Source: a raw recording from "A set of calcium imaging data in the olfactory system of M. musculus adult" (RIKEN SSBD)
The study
Two-photon GCaMP imaging in living adult mice of olfactory sensory neurons and of mitral/tufted cell dendrites in olfactory bulb glomeruli, under controlled nasal airflow and odor. Trials vary airflow rate, odor, odor dilution, and periodic versus continuous airflow.

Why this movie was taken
It is one trial of a concentration series using amyl acetate and ethyl hexanoate; the caption assigns this file to amyl acetate 1:300 (odor and dilution inferred from a file label). The mouse is tracheotomized, with artificial sniffing at one cycle per 0.6 s (inferred). GCaMP3 reports calcium in mitral/tufted cells (dendrites in glomeruli, inferred). Both panels show the same 509 x 24 µm strip, 0.66 µm per pixel. Top, gray: fluorescence, fixed contrast, lightly smoothed. Bottom: dF/F against the mean of 48-53 s, 4 µm blur: black no change, red +30%, yellow +80%, white +150% or more, blue -25%, cyan -50%. The fixed scale can clip. 207 frames, 0.106 s apart, each the mean of 3 scans, cover 48.0 to 69.8 s of a 73 s recording. Odor onset was not recorded; about 55 s is inferred from sampled trials of this series. No motion or bleaching correction, so apparent changes may include drift. The trial may be uneventful.

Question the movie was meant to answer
Does the calcium signal in this strip change around odor presentation, and if so where, when, in which direction, and with what relation to the sniff cycle?

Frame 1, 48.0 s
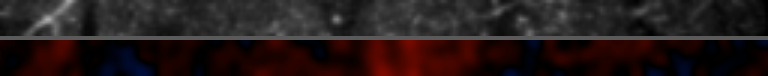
This strip probably crosses several glomeruli of the olfactory bulb, where sensory axons carrying one receptor type release glutamate onto the apical dendrite tufts of mitral and tufted cells. Depolarization and spikes spreading into those tufts open calcium channels, and GCaMP3 reports the resulting calcium, with a lag of roughly a tenth of a second or more. Periglomerular and short-axon cells, known from other work, can restrain both the sensory terminals and the tufts, so an odor can raise or lower calcium. Because the mouse breathes through its trachea, a pump sets nasal airflow. Air alone can drive sensory neurons, partly through their mechanosensitivity (PMC8007577), so the tufts may follow the 0.6 s cycle before any odor arrives. The experiment asks what dilute amyl acetate adds.

The tufts are now at rest, probably seven seconds before odor. Resting GCaMP3 fills a finely grained neuropil, crossed at one end by a brighter oblique process, probably a dendrite; dark gaps could be capillaries or unlabelled cells. Calcium sits about 10% above the baseline mean in one central stretch of neuropil, just past a small bright spot, with weaker patches elsewhere. That could be a sniff-locked peak, spontaneous activity or noise; one frame cannot separate them.

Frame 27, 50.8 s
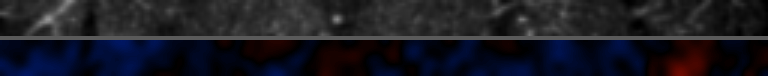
The tufts already follow the artificial sniff before any odor, rising and falling once per 0.6 s without a lasting change. Tissue around the oblique dendrite peaks near 48.6, 49.2, 49.8 and 50.4 s, swinging about 7% either side of baseline. The central stretch past the bright spot starts about 9% high, sinks to 7% low by 49.0 s and is high again at 49.8 and 50.4 s, so its early rise was one phase of this rhythm.

The neighbouring blocks do not peak together. The far end leads the dendrite-side tissue and the central stretch by roughly 0.1 s, as expected if each glomerulus receives sensory axons with their own airflow timing. The block across the dark gap from the dendrite adds a slower fluctuation, from about 9% low at 49.0 s to 12% high at 49.3 s, which could be spontaneous.

The dendrite and the neuropil around it brighten equally and in step, while neither moves sideways, so calcium explains the rhythm better than focus. Airflow acting on mechanosensitive sensory neurons is the likely drive; sniff-locking without odor is known from other work (PMC7378796).

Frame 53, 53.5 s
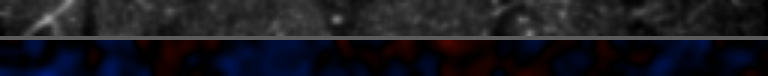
The tufts keep their steady airflow rhythm before the inferred odor onset, with no net gain or loss of calcium. Tissue around the oblique dendrite peaks near 51.0, 51.6, 52.2, 52.8 and 53.4 s, one sniff apart each time, and sinks 5-8% below baseline between. The block across the dark gap reaches about 10% above baseline at 51.1 s, its largest rise here, then returns to smaller swings. The low signal over much of the strip at 53.1 s is a trough of the same rhythm, and the mixed pattern at 53.5 s comes as neighbouring blocks fall at slightly different moments.

The consistency over five further cycles makes airflow-driven sensory input much more likely than spontaneous bursts, although small irregular events ride on it. Each block keeps its own phase, with the far end leading, so glomeruli probably receive differently timed input or inhibition. The dendrite and neighbouring landmarks hold position, so lateral movement cannot produce the rhythm.

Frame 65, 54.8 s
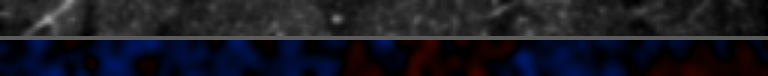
The tufts still show only the airflow rhythm, and no lasting odor response. Signal around the oblique dendrite is about 7% low at 53.7 s, 10% high at 53.9 s, near baseline at 54.1 s, 5% low at 54.3 s, 11% high at 54.6 s and slightly low by 54.8 s, one full swing per sniff. The stretch beyond the bright spot follows, reaching about 10% at 54.6 s, while the tissue just before the spot swings only 2-3%. Air-driven sensory input is therefore uneven between glomeruli.

The falls take about half a cycle, roughly 0.3 s, and are small. They are not too fast for this indicator: GCaMP3 decays in about 0.22 s in beating heart cells (PMC4630588). Focus shift fits worse, because the dendrite, its side branch and the neuropil between them brighten together rather than sharpening, and the bright spot, which should be most sensitive to depth, hardly changes. Small movement may add to the swings but is unlikely to cause them.

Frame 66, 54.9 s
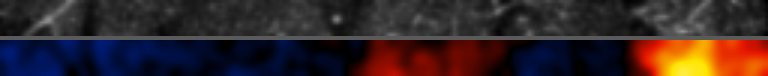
The tufts in the neuropil at the end far from the oblique dendrite have abruptly become strongly active, the first change clearly larger than the earlier airflow rhythm. From near baseline at 54.8 s, calcium reaches about 40-90% above it one frame later across at least 90 µm, cut off by the strip's end. Raw fluorescence rises too, and fine processes there brighten in place. The sharp edge and glomerulus-like width suggest that mitral/tufted dendrites sharing one receptor's input were depolarized together. Focus shift is a poor explanation, since the oblique dendrite's surroundings stay slightly low.

The timing matches the inferred odor onset, so amyl acetate carried in by one sniff probably triggered a synchronous volley from sensory axons. A strong spontaneous burst remains possible until the rise persists or repeats with the cycle. The block beyond the bright spot, near baseline at 54.8 s, is now evenly about 12% high; that is barely above its earlier sniff peaks of about 10%, so a second responder is only a guess.

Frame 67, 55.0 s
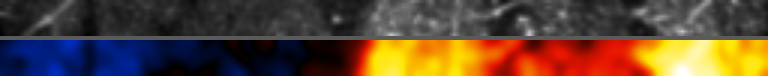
Mitral/tufted tufts across more than half the strip are now active, so the response has spread beyond the far end within about 0.1 s. The block beyond the bright spot jumps from about 12% to 70% above baseline, which makes the second responder I only guessed at convincing. Far-end calcium climbs further, past 100% at its core. The stretch between them, slightly low one frame ago, reaches about 25-30%. Raw fluorescence rises and fine processes brighten in place.

The two strong blocks, each about 85-90 µm wide, probably belong to separate glomeruli. The far end's slight lead could reflect a receptor more sensitive to amyl acetate, but it also led the airflow rhythm before odor, so earlier sensory timing is enough. The weaker middle may be a third glomerulus, or tissue receiving blurred signal from both neighbours.

The dendrite-side half is starting to go the other way. Around the oblique dendrite calcium sinks to about 12% low just when the rhythm should carry it upward, and the block across the dark gap falls to 10% low. Odor suppression of these tufts is possible, though one frame cannot show it.

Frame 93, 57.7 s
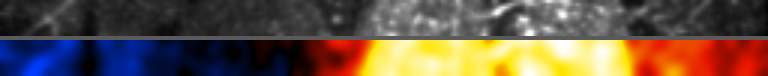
Odor-driven activity is now sustained and visibly paced by the sniff, but evolves differently in each block of tufts. Far-end calcium peaks first, near 150% at 55.5 s, then steps down with each cycle to about 80% at 57.3 s and 40% in the trough at 57.7 s. The block beyond the bright spot reaches about 145% by 55.7 s and returns to almost that level on every sniff, sinking to 105-115% between. The middle stretch climbs from under 30% to about 135% by 55.8 s and stays high, so it is no mere blur: it holds its own active tufts, with a sharp border against the fading far end.

Because its neighbours stay active, the far end's decline is not odor removal. Receptor adaptation or feedback inhibition by periglomerular cells probably curtails it. The modest rise around the bright spot may be scattered light.

Tufts on the dendrite side are suppressed: calcium averages about 15% low around the dendrite and 12% low across the dark gap, and their sniff rhythm shrinks to a fraction of its resting size. Losing the rhythm as well as the mean suggests less sensory drive reaches these tufts, directly or through inhibition; focus shift would not remove it.

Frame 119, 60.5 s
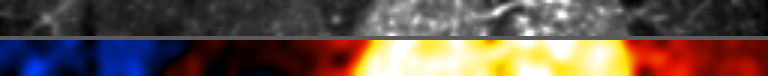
Amyl acetate is probably still reaching the nose with each sniff, because two neighbouring blocks of tufts hold their calcium high more than five seconds after onset. Beyond the bright spot the tufts peak near 135-140% and sink to 95-105% every 0.6 s; the middle swings less, between about 117% and 137%, partly because the brightest spots clip. Their peaks nearly coincide. Successive peaks fall only slightly, so these mitral/tufted cells show little net adaptation.

The far-end tufts keep declining, from sniff peaks near 70% at 58.0 s to about 28% at 60.4 s, with troughs near 10% by 60.2 s. Receptor adaptation or local inhibition specific to that glomerulus remains the likely reason.

Dendrite-side tufts stay about 15% below baseline on both sides of the dark gap, still with a weakened rhythm. The tissue between them and the active block beyond the spot stays at baseline although it lies closer to the excited tufts, so suppression picks out particular glomeruli rather than spreading with distance. In other work M/T suppression nearly always accompanies reduced glutamate release (PMC8059884), while lateral inhibition comes from a scattered few glomeruli (PMC6367436); either could act here.

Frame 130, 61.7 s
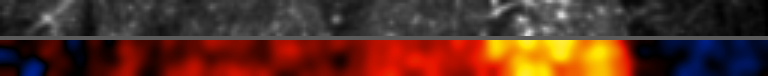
The odor response is now shutting down, so amyl acetate has probably stopped reaching the nose about six seconds after onset. Between 60.8 and 61.1 s the blocks change almost together. Suppressed tufts on the dendrite side jump from about 14% low to 15% high, the block across the dark gap follows to 19% high, and their full sniff rhythm returns. That abrupt rebound is what release from suppression, or recovered sensory drive, would give. The quiet tissue before the bright spot also rises, to about 17% at 61.8 s.

The block beyond the bright spot is still above 100% at 61.1 s, then falls smoothly to about 68% at 61.4 s and 26% at 61.7 s. It halves in about 0.3-0.4 s, which shows how fast GCaMP3 can fall here once drive stops. Far-end calcium slips slightly below baseline, suggesting lingering inhibition or adaptation.

Middle tufts drop from about 120% at 60.7 s to 66% at 61.1 s, just when their next sniff peak is due, recover to 95% at 61.5 s and slip again. Their rhythm has slipped by about half a cycle while the dendrite side keeps its former timing, so tissue movement is a poor explanation.

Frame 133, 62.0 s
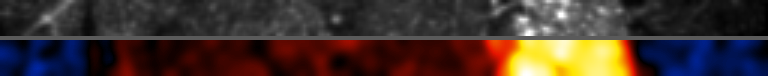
The middle tufts stay strongly active but now burst at the opposite phase of the sniff, while their neighbours switch off. Their calcium bottoms near 57% at 61.8 s, then climbs within about 0.2 s to just over 100%, with fine processes brightening in place. This peak follows the one at 61.5 s by about one sniff, but both fall roughly half a cycle away from the peaks kept during the odor. A clock still drives these tufts, then, but the moment of drive within each cycle has moved by about 0.3 s. Residual odor leaving the epithelium, a prolonged afterdischarge gated by inhibition at the former peak, or airflow drive alone with changed timing could each do this.

Tufts beyond the bright spot instead fall steadily from about 26% to 8%, as expected when drive has ended and GCaMP3 is decaying. Far-end tufts sit slightly below baseline, without their usual rhythm.

Tissue around the oblique dendrite drops from about 4% high to 7% low as the middle rises, and the block across the dark gap settles toward baseline. Both are in the falling half of their ordinary airflow rhythm, so no renewed inhibition is needed.

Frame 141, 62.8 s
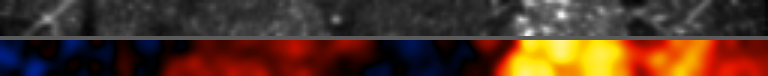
The far-end tufts are switching back on, although they were the first to decline during the odor. Their calcium goes from about 8% below baseline at 62.0 s to 20% above at 62.3 s, eases to about 5% by 62.6 s, then reaches roughly 50% by 62.8 s, and an oblique process brightens in place. Each step falls on successive sniffs, so this delayed OFF response is paced by airflow. It is probably rebound or release from inhibition, or recovery from adaptation as amyl acetate clears. Falling odor concentration could also restore receptor drive.

The middle tufts stay strongly active, peaking near 62.0-62.1 s and again at 62.6 s, and dip near 68% at 62.3 s. Far-end and dendrite-side tufts peak when the middle dips. Before odor these blocks peaked within about 0.1 s of each other, and only the middle has changed its timing, so the opposition reflects its new phase rather than a common focus shift.

Tufts beyond the bright spot have fallen to slightly below baseline and lost their sniff rhythm, as if their drive is now held off.

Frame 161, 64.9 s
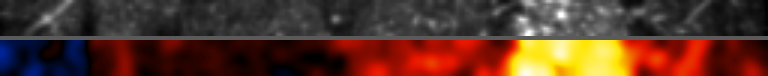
The tufts beyond the bright spot are becoming active again after a silent period. Their calcium rises from slightly below baseline at 63.1 s to about 7% above at 63.9 s and 20% by 64.9 s, and fine processes brighten in place. Those two end frames lie three sniffs apart, so sniff phase or rhythmic focus shift cannot easily explain the gain. This build-up takes about 2 s, unlike the abrupt jump at onset, which suggests slow recovery from inhibition or adaptation, or a delayed OFF response, rather than a new odor pulse.

The far-end tufts keep their late activation, swinging between about 25% and 60% with each sniff. The middle tufts peak at 100-110% every 0.6 s and sink to 60-75% between, probably from residual amyl acetate or prolonged afterdischarge.

Middle calcium is near its highest at 63.2, 63.8 and 64.4 s, when the far end and the oblique dendrite are low. Neighbouring glomeruli are thus taking turns within one sniff cycle. Differently timed sensory drive, or inhibition of one by another, could separate them; a shared movement of the tissue would not explain why only the middle reversed after the odor.

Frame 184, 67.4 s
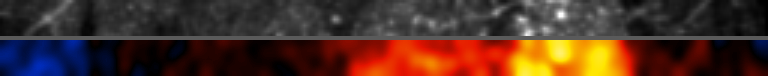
The tufts beyond the bright spot keep recovering while the middle tufts slowly lose activity, so late dynamics differ between neighbouring glomeruli. Calcium beyond the bright spot builds from about 20% to roughly 35% above baseline by 65.6 s and stays near there through 67.4 s, with only small sniff swings. That steadiness supports a real delayed response, probably recovery from inhibition or adaptation.

Middle sniff peaks fall from about 98% at 65.0 s to 92% at 66.2 s and 71% at 67.4 s, and the troughs fall with them. Residual odor drive or afterdischarge is probably waning while its pacing continues.

Far-end tufts swing between about 10% at 66.2 s and 30% at 66.5 s and are at 7% at 67.4 s, another trough. Their sniff peaks shrink from about 44% to 30%, so the late activation is fading slowly rather than switching off. Far-end and dendrite-side tufts still peak close together, as before odor, and the middle about a third to half a cycle away. These swings are best read as airflow-locked drive with glomerulus-specific timing. Around the oblique dendrite calcium averages only about 5% low, much less than during the odor.

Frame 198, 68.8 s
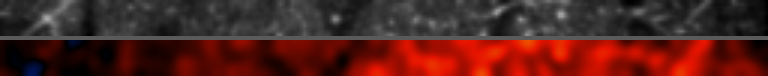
The middle tufts are now losing their prolonged activity, the clearest real change here. Their sniff peaks fall from about 71% above baseline at 67.4 s to 58% at 68.0 s and 43% at 68.6 s, and their troughs from 35% to 26%, with the signal near 24% and still falling at 68.8 s. Peaks and troughs sink together by a similar step on each cycle, so this is a loss of drive and not a change of sampling phase. Residual amyl acetate or afterdischarge is probably ending, with GCaMP3 following. The tufts beyond the bright spot ease only from about 35% to 25-30%, so the two neighbours now look almost alike and their border nearly disappears.

Far-end tufts show little further trend: they are about 20-25% high at 67.6, 68.2 and 68.8 s and near 6% between, one swing per sniff. Tissue around the oblique dendrite moves from about 12% low to near baseline on the same rhythm, while the middle moves nearly oppositely because it kept its shifted phase. The block across the dark gap briefly rises to about 20% at 67.8 s and 17% at 68.4 s, more than its usual sniff peaks; that could be a spontaneous burst.

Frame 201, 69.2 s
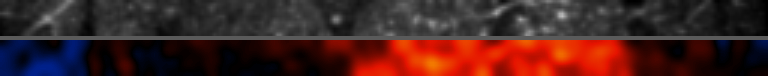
The middle tufts complete another sniff-locked swing on top of their waning response. Their calcium dips to about 16% above baseline at 69.0 s, then returns to roughly 32% by 69.2 s. One cycle earlier the trough was 26% and the peak 43%, so the slow loss continues by about 10 percentage points per sniff, and the rhythm rides on it.

Tufts beyond the bright spot stay near 25-30%, so their late activity persists. Far-end calcium falls from about 22% to 5%, and its oblique process fades in place, restoring the border with the middle. Tissue around the oblique dendrite goes from about 4% high at 69.0 s to 7% low as the middle rebounds.

The blocks pass through the cycle in a fixed order: the far end starts to fall first, the dendrite side follows within about 0.1 s, and the middle rises last. Far end and middle can therefore fall together until 69.0 s while dendrite-side tissue holds. A staggered sequence like this fits glomeruli driven at different sniff phases better than a single movement of the tissue.

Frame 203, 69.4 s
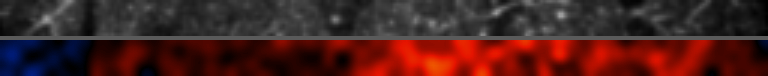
The far-end tufts swing up again about one sniff after their last high, so the airflow rhythm continues without a new lasting response. Their calcium goes from about 5% above baseline at 69.2 s to roughly 18% by 69.4 s. The rise includes the oblique process and the surrounding neuropil, and the border with the middle blurs as the middle tufts ease from about 32% to 18%. Tufts beyond the bright spot slip only slightly, to about 25%, so their late activity persists.

Tissue around the oblique dendrite bottoms near 10% low at 69.3 s and is still about 5% low at 69.4 s, already climbing. The far end therefore rises just ahead of it, by under 0.1 s, the same lead it had before any odor. This stable order points to differently timed sensory drive. A tilt of the tissue could also raise one end slightly before the other, but the dendrite and its neighbours hold position and sharpness while they dim and brighten.

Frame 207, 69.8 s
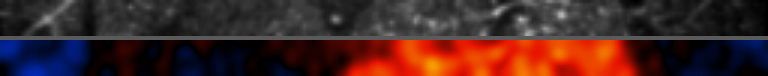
The middle tufts go through another full sniff-locked swing as their response fades toward the resting rhythm. Their calcium sinks to about 8% above baseline at 69.6 s, one cycle after the 16% dip at 69.0 s, then climbs within about 0.2 s to roughly 39%. The deeper trough says the slow loss continues; the last peak is slightly above the 32% at 69.2 s, so one larger sniff response is possible, but a single final frame cannot show that the decline has paused. Weak drive from residual amyl acetate or airflow persists in this glomerulus. The tufts beyond the bright spot rise more modestly, from 23% to about 35%, now in step with the middle, so both blocks are still above rest at the end of the movie.

Tissue around the oblique dendrite peaks slightly above baseline at 69.5 s, then falls to about 9% low as the middle rises, and the far end sinks to baseline. Dendrite side and far end keep their pre-odor timing and order. The middle, and now the weakly modulated block beyond the spot, remain nearly opposite to them. The odor has thus left behind both slow calcium changes and an altered sniff phase in particular glomeruli.

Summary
Inhaled odor makes sensory axons release glutamate onto mitral/tufted tufts in olfactory bulb glomeruli, and GCaMP3 reports the tufts' calcium. From 48.0 to 54.8 s the tufts followed the 0.6 s sniff with swings of a few percent, probably airflow-driven. At 54.9 s the far-end tufts jumped to 40-90% above baseline. By 55.0 s the tufts beyond the bright spot reached about 70% and the middle stretch 25-30%.

The three blocks, probably separate glomeruli, then diverged. The far end peaked near 55.5 s and faded over several sniffs, while the other two stayed near 120-145% until about 61 s, when amyl acetate probably stopped arriving. Dendrite-side tufts were suppressed about 12-15%, with a weakened rhythm, from 55.0 to 60.9 s, then rebounded. The middle reversed its sniff phase at 61 s, peaked near 110% per sniff until about 64 s and faded to 30-40%. The far end reactivated at 62.3-62.8 s. Tufts beyond the bright spot fell just below baseline near 63 s, then regained about 35%.

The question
Largely answered for this trial. Calcium rises between 54.8 and 55.0 s in three adjoining blocks, falls in the two dendrite-side blocks, and stays near baseline in the tissue between them. The changes reverse or diverge at 60.9-61.1 s; a companion ethyl hexanoate trial of the same field also changes at about 55 and 61 s, which supports these as odor onset and offset.

Activity is locked to the sniff. Before odor every block oscillates at 0.6 s with its own phase, the far end leading by about 0.1 s, and nearly the same phases recur in the companion trial. Odor enlarges the rhythm in responding tufts to tens of percent and shrinks it in suppressed ones. After odor, middle peaks move by about half a cycle while the dendrite side and far end keep their phase. Movement is an unlikely cause: lateral shift at the sniff period is under 0.1 µm, the bright spot hardly varies, and one block reverses alone. The true inhalation phase and odor onset were not recorded, and one trial cannot show concentration dependence.

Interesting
1. The far-end tufts respond first but fade while their neighbours stay active. A sensitive receptor that adapts, or strong periglomerular inhibition, could explain this, though this block also leads the rhythm in plain air. I am confident of the time course, not of the mechanism. Imaging the sensory axons separately, across dilutions and with GABA receptors blocked, would distinguish these.

2. The middle tufts stay active for seconds after the odor but burst at the opposite sniff phase, with swings of about 40 percentage points. Odor leaving the epithelium, inhibition at the former peak, or afterdischarge paced by airflow are candidates. I am confident of the reversal, since it holds for many sniffs and starts at offset. Stopping airflow at odor offset, with a photoionization detector in the nose, would test whether it needs airflow or residual odor.

3. Suppression picks out the dendrite-side tufts, takes most of their rhythm, and ends with a jump at 61 s. In the companion trial the middle block, excited here, is about 9% low and loses its rhythm, so suppression is odor-specific and not a property of this tissue depth. Reduced glutamate release usually accompanies such suppression (PMC8059884), but lateral inhibition is possible; my confidence in the suppression is high, in its cause low. Imaging glutamate and calcium in the same glomerulus, and silencing short-axon cells, would separate them.

